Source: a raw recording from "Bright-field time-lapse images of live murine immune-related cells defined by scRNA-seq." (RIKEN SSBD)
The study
The depositors filmed single live mouse cells in bright field, then isolated each with an automated cell picker and assigned its type by single-cell RNA sequencing. One set covers three cell lines (T cell, leukemia, hematopoietic progenitor); the other covers primary peripheral blood mononuclear cells (CD4+ T, CD8+ T and B cells).

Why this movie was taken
It is one of many recordings in the primary blood set, made to pair a cell's live images with its sequenced type; it was not chosen for any event. It shows one cell typed as CD4+ T. No treatment, stimulus or control is recorded; medium, temperature and substrate are unknown. Images are greyscale transmitted light, one focal plane, 20x objective (Nikon Ti2-E). There is no fluorescent marker: brightness is optical contrast and depends on focus. 30 frames, 1 min apart, 0 to 29 min. The field is a 32 x 32 µm crop, enlarged 4x to 0.08 µm per pixel, with fixed contrast and no frames dropped or averaged. The crop appears to be re-centred on the cell in each frame (inferred), so travel across the dish cannot be read.

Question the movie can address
What, if anything, changes in the cell's outline, size, internal texture and optical contrast over 29 min?

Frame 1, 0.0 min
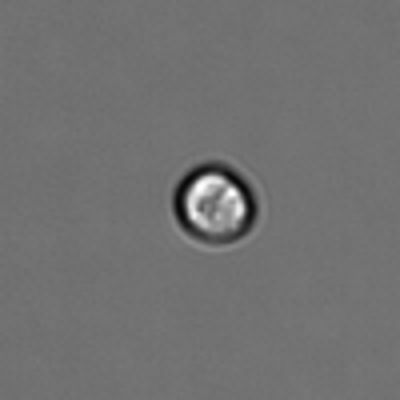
This is a single mouse CD4+ T cell from blood, a helper lymphocyte whose identity comes from the RNA sequencing done after filming, not from its appearance. In such cells generally, a dense nucleus fills most of the volume, leaving a thin shell of cytoplasm with a few mitochondria under an actin cortex and a membrane folded into microvilli. Circulating T cells are kept round by cortical tension. When chemokine or adhesion signals arrive, they polarise within minutes, with an actin-rich front and a trailing uropod; antigen contact makes them spread, and over many hours of activation they enlarge. With no stimulus recorded here, the recording tests what an isolated cell does by itself over half an hour.

At the start the cell is compact and unpolarised, about 6.5 µm across its dark rim, which fits a small, resting lymphocyte rather than an enlarged blast. It shows no lamellipodium, uropod or bleb, only a slightly flattened side, so the cortex is probably holding it nearly round with little adhesion. The sharp, continuous rim and strong refraction suggest an intact membrane. The mottled interior probably reflects clumped chromatin and overlying organelles, but without a label, and with contrast depending on focus, these cannot be assigned.

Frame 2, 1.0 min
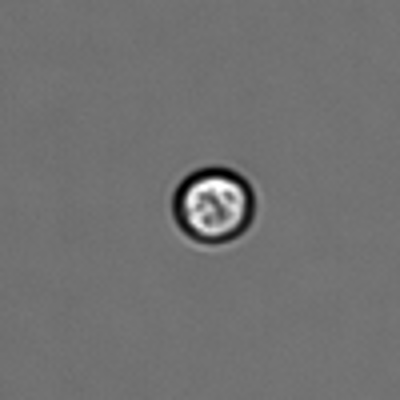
The T cell has rounded up slightly within a minute: the flattened side has bulged out and the outline is now a smooth, slightly wide oval, about 6.6 by 6.2 µm. Cortical actomyosin tension could do this by smoothing a shallow dent, but a loosely attached cell that rolled or tilted would look the same. It shows no leading edge, uropod or bleb, so it has not polarised.

The interior now resolves into several separate dark patches around a curved central one, where it was diffusely mottled before. Mouse lymphocyte nuclei are known for clumped heterochromatin, and some patches may be such clumps, although organelles above or below the nucleus could also contribute. Chromatin is unlikely to reorganise across a whole resting nucleus in one minute. Rotation of the cell or its nucleus, or a small focus shift, is more plausible; the darker, more even rim favours some focus change, so the slightly smaller height is not evidence of volume loss.

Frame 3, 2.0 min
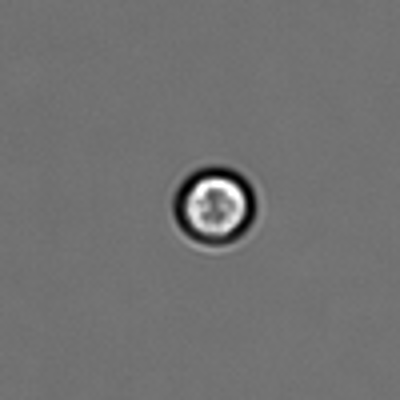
The T cell has become almost circular, about 6.5 by 6.3 µm, as the slight oval of a minute ago evened out. A tense cortex around an unattached or barely attached cell would relax toward this shape, but the difference is close to measurement error, and a small tilt of an oval cell would look the same. The unchanged size gives no sign of swelling or shrinkage, and there is still no protrusion or uropod.

The larger change is inside: the separate dark patches and slanting central band have given way to a fainter, lobed cluster in the middle, surrounded by a broader clear zone. That is a second complete change of pattern in two minutes, which fits a cell or nucleus turning so that different chromatin clumps and organelles come into view. The stronger halo outside the rim also points to a focus shift, so neither chromatin decondensation nor organelle clustering can be inferred.

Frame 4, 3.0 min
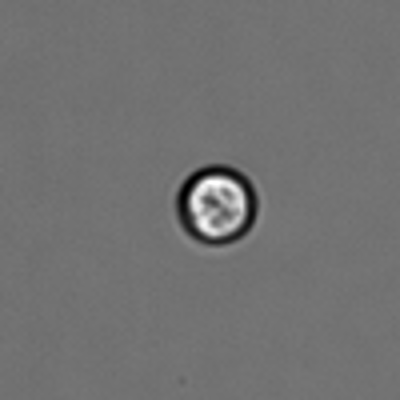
The T cell keeps its round, unpolarised form while its interior presents yet another view. The outline is circular within measurement error, about 6.5 µm each way, with no protrusion, bleb or uropod, so cortical tension still appears to dominate and the volume seems steady.

Inside, the faint central lobes have given way to a darker slanting band, a separate patch on one side and a lower lobe. Distinct patches reappearing so soon argues against lasting chromatin decondensation at 2 min. They may be heterochromatin clumps or overlying organelles, but cannot be matched one to one with those at 1 min.

Whole-cell turning needs no motor activity: an unattached sphere this size in watery medium would be expected to rotate by tens of degrees per minute from thermal motion alone, though more slowly near a surface. Active nuclear rotation remains possible, and the weaker outer halo means focus has probably shifted too.

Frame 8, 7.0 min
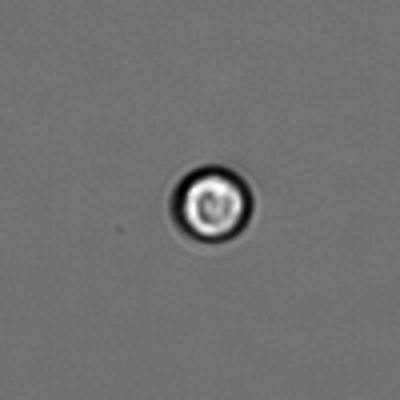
The T cell has stayed round and unpolarised while its interior keeps presenting new views, so turning in place or rolling still explains it best. At each minute the dark patches take a new arrangement: two broad side lobes, then a steep band, then slanting patches, and now a curved, nearly closed figure around a paler centre. That figure is probably a projection of heterochromatin clumps and organelles at this tilt and focus, not a newly ring-shaped nucleus.

The outline gained shallow corners at 4 and 5 min, then smoothed again. At about 6.6 by 6.4 µm, the cell shows no net swelling, shrinkage or spreading, and no lasting protrusion.

A speck nearby has shifted roughly 13 µm relative to the cell in four minutes. If the speck is fixed to the dish, the cell is drifting or rolling without a leading edge; if it floats, its own diffusion or flow could explain this. So the shift fits weak attachment but does not prove it, nor does it show crawling.

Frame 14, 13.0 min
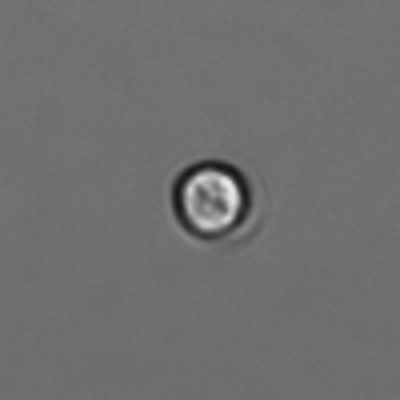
The T cell has broken its plain round form by pushing out a thin, pale extension on one flank, which is already drawing back. It is absent at 10 min, first seen at 11 min, reaches about 2 µm beyond the rim at 11 to 12 min, and has receded to about 1.4 µm by 13 min. Its low contrast implies thin or dilute contents, with no visible organelles. It could be a bleb, membrane lifted off the cortex by internal pressure, or a flat actin-driven sheet; the smooth arc slightly favours a bleb. Blebs in other cells expand for 10 to 30 s and are pulled back over 1 to 2 min by a cortex that re-forms inside them (PMC4632591), so the slow withdrawal here is near that range. Nothing reports membrane damage.

The main body remains about 6.5 µm wide, so it is not measurably shrinking. Its weaker rim could mean lower density, a flatter cell or defocus. The internal patches hold their arrangement from 11 to 12 min and change again by 13 min, while the extension stays on one side. That weakens my earlier preference for free whole-cell tumbling; nuclear rotation or turning around the extension's axis fits better.

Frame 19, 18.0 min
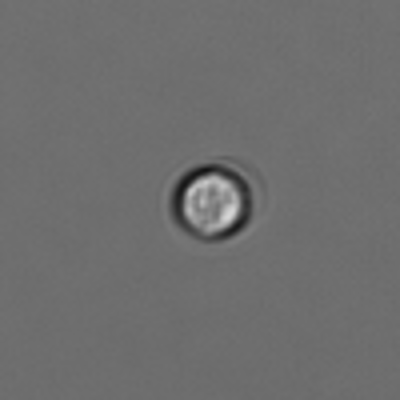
The T cell pushes out and takes back this flank repeatedly, rather than carrying one fixed blister. By 14 min the pale extension has sunk to a low shoulder with no separate edge. At 15 min the flank swells again, to nearly 2 µm beyond the rim and with bright contents, and by 16 to 17 min that bulge is gone, leaving only a corner on the body. Loss and return within a minute or two fits a bleb cycle, in which a renewed cortex contracts the bare membrane back before it gives way again. An actin-driven ruffle sampled once a minute could look similar.

What lasts to 18 min is a fainter arc on the adjoining flank, 1 to 1.5 µm out. It is visible beside the bulge at 15 min, and weakly at 13 min, so two protruding zones overlap in time. The shift of the clearest part around the flank therefore does not show that a blister travelled or that the cell turned. The arc may be membrane slow to be retracted or a thin lamella; its one-sidedness argues against a simple diffraction fringe.

The main body remains about 6.5 µm across with a closed rim, so there is no sign of lysis or clear shrinkage. Its overall contrast is down to about two thirds of that in the first ten minutes. The finer, paler internal pattern came with that drop and may reflect tilt or focus; it does not establish chromatin change.

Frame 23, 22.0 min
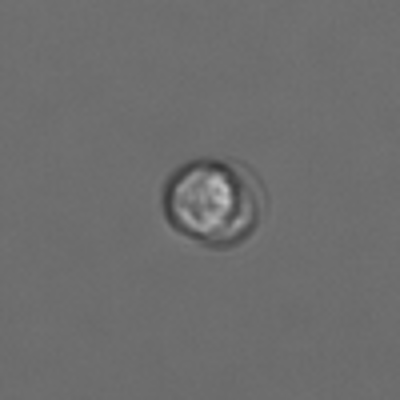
The T cell bulges again on the flank that protruded at 11 to 13 and at 15 min, now with denser contents, so this stretch of surface is a recurring weak or active site. The bulge appears at 19 min, is gone at 20 min when the body is nearly round, returns at 21 min and is clearest at 22 min, 1.5 to 2 µm beyond the body. Its dark edge and bright contents resemble the body's own, suggesting that cytoplasm has filled it, whereas the older arc on the adjoining flank remains faint and thin.

The best guess is repeated blebbing: cortical pressure pushes cytoplasm through the same site, leaving the inner boundary as old cortex or the edge of the nucleus. A fixed bulge rotating in and out of view is less likely, because it would have to return to the same flank each time; a broad ruffle could look similar.

Contrast has fallen further since 18 min, to less than half its early value at 21 to 22 min, but it was higher in the rounder 20 min frame. Part of the drop may therefore come from the cell being thinner while it bulges; defocus or dilution could add to it. The outline remains closed, with no sign of lysis or a stable polarised front.

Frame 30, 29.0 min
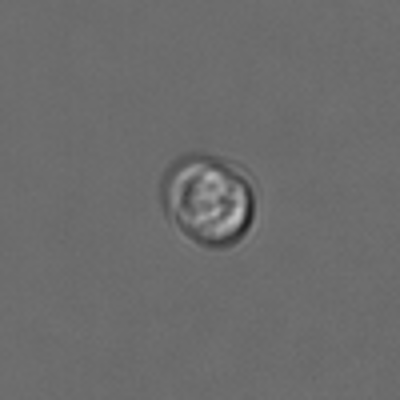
The T cell swings between a compact sphere and a strongly deformed body. At 23 min it draws its dense bulge in completely and is round again, about 6.7 µm across, with a rim much stronger than a minute before. By 25 min the usual flank has pushed out its largest bulge yet: the cell is two-lobed, about 9 by 6 µm, with a dark groove between body and bulge. A contractile cortex that periodically gives way at one site would produce this. The recovery at 23 min argues against a lasting dilution of the contents and shows that the shape change is reversible.

From 26 min the pattern reverses. The outline is shorter, pale contents lie behind a thin shell on the opposite flank at 26 to 27 min, and at 28 min that flank is a lobe, the cell about 8.6 by 6 µm with a slight waist; by 29 min it is a broad crescent set off by a dark inner arc, probably old cortex or the nuclear edge. A fresh bleb opposite the first could do this. Alternatively, the nucleus and main contents flowed into the 25 min bulge, leaving the former body as the trailing lobe, as in bleb-driven crawling; rolling is also possible. The re-centred view hides any travel. The faint arc stays on its flank, so simple turning in the image plane did not carry the bulge across.

The movie ends with a closed outline, low contrast, and no lysis, clear shrinkage or lasting front. Cortical stress, early apoptosis or an attempt at motility could each underlie this activity.

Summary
A resting CD4+ T cell stays round because a tensioned actin cortex encloses a small volume, mostly nucleus; local weakening of the cortex, or its remodelling by actin, lets the surface protrude. From 0 to 10 min this cell stayed round, about 6.5 µm across, without a lasting protrusion. Its internal pattern changed nearly every minute, fitting rotation of the cell or nucleus plus focus shifts. At 11 min a thin, pale extension appeared on one flank and receded by 14 min. The same flank bulged again at 15, 19, 21 to 22 and, most strongly, 25 min, when the cell was two-lobed and about 9 µm long. Between these episodes it rounded up, completely so at 23 min. A fainter arc persisted on the adjoining flank. From 26 to 29 min a lobe occupied the opposite flank: a new bleb, or the rear left behind as contents flowed into the earlier bulge. The cell ended deformed but unlysed, with no lasting front.

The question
The movie answers this partly. Outline change is clear: the cell is nearly circular to 10 min, then alternates between bulged and round, and ends about 8.6 by 6 µm. The main body stayed near 6.5 µm through 23 min; the longer outline at the end is not proof of larger volume. Internal texture changed throughout, but chromatin and organelles cannot be assigned. Optical contrast was steady to about 9 min, fell to about two thirds by 14 to 15 min, and was about 45% at 29 min. It was lowest in deformed frames and recovered to about 70% when the cell rounded at 23 min, so it partly follows shape. Focus, flattening and dilution remain unseparated.

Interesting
1. The cell switched from a quiet to a repeatedly protruding surface without a recorded stimulus. Another CD4+ T cell of this set, also with no recorded treatment, bulges and rounds up throughout its half hour, while two others and a B cell stay nearly round. Such activity therefore need not mean dying; attempted motility, cortical stress or early apoptosis remain possible. I am fairly sure of the switch, unsure of its cause. Annexin V with a viability dye and LifeAct, plus a low-illumination control, would help separate these.

2. Contrast fell as the surface became active, yet rebounded within a minute at 23 min. Lasting dilution would not reverse so fast; flattening while protruding, plus focus drift, fits better. Another CD4+ cell in the set gained contrast by more than half while staying round, so contrast alone says little about the cell. My confidence in a biological cause is low to moderate. Z-stacks with quantitative phase imaging would separate volume, thickness and dry mass.

3. Bulges recurred on one flank every two to four minutes, near the pace of bleb cycles in other cells, where retraction takes 1 to 2 min (PMC4632591), before a lobe appeared opposite. One stretch of cortex may have been persistently weak, and the contents may finally have moved through it. Confidence is moderate for recurrence, low for movement of contents, since rolling could mimic it. Membrane, actin and ezrin markers with a nuclear dye, imaged in 3D every few seconds in an uncropped field, would test this.

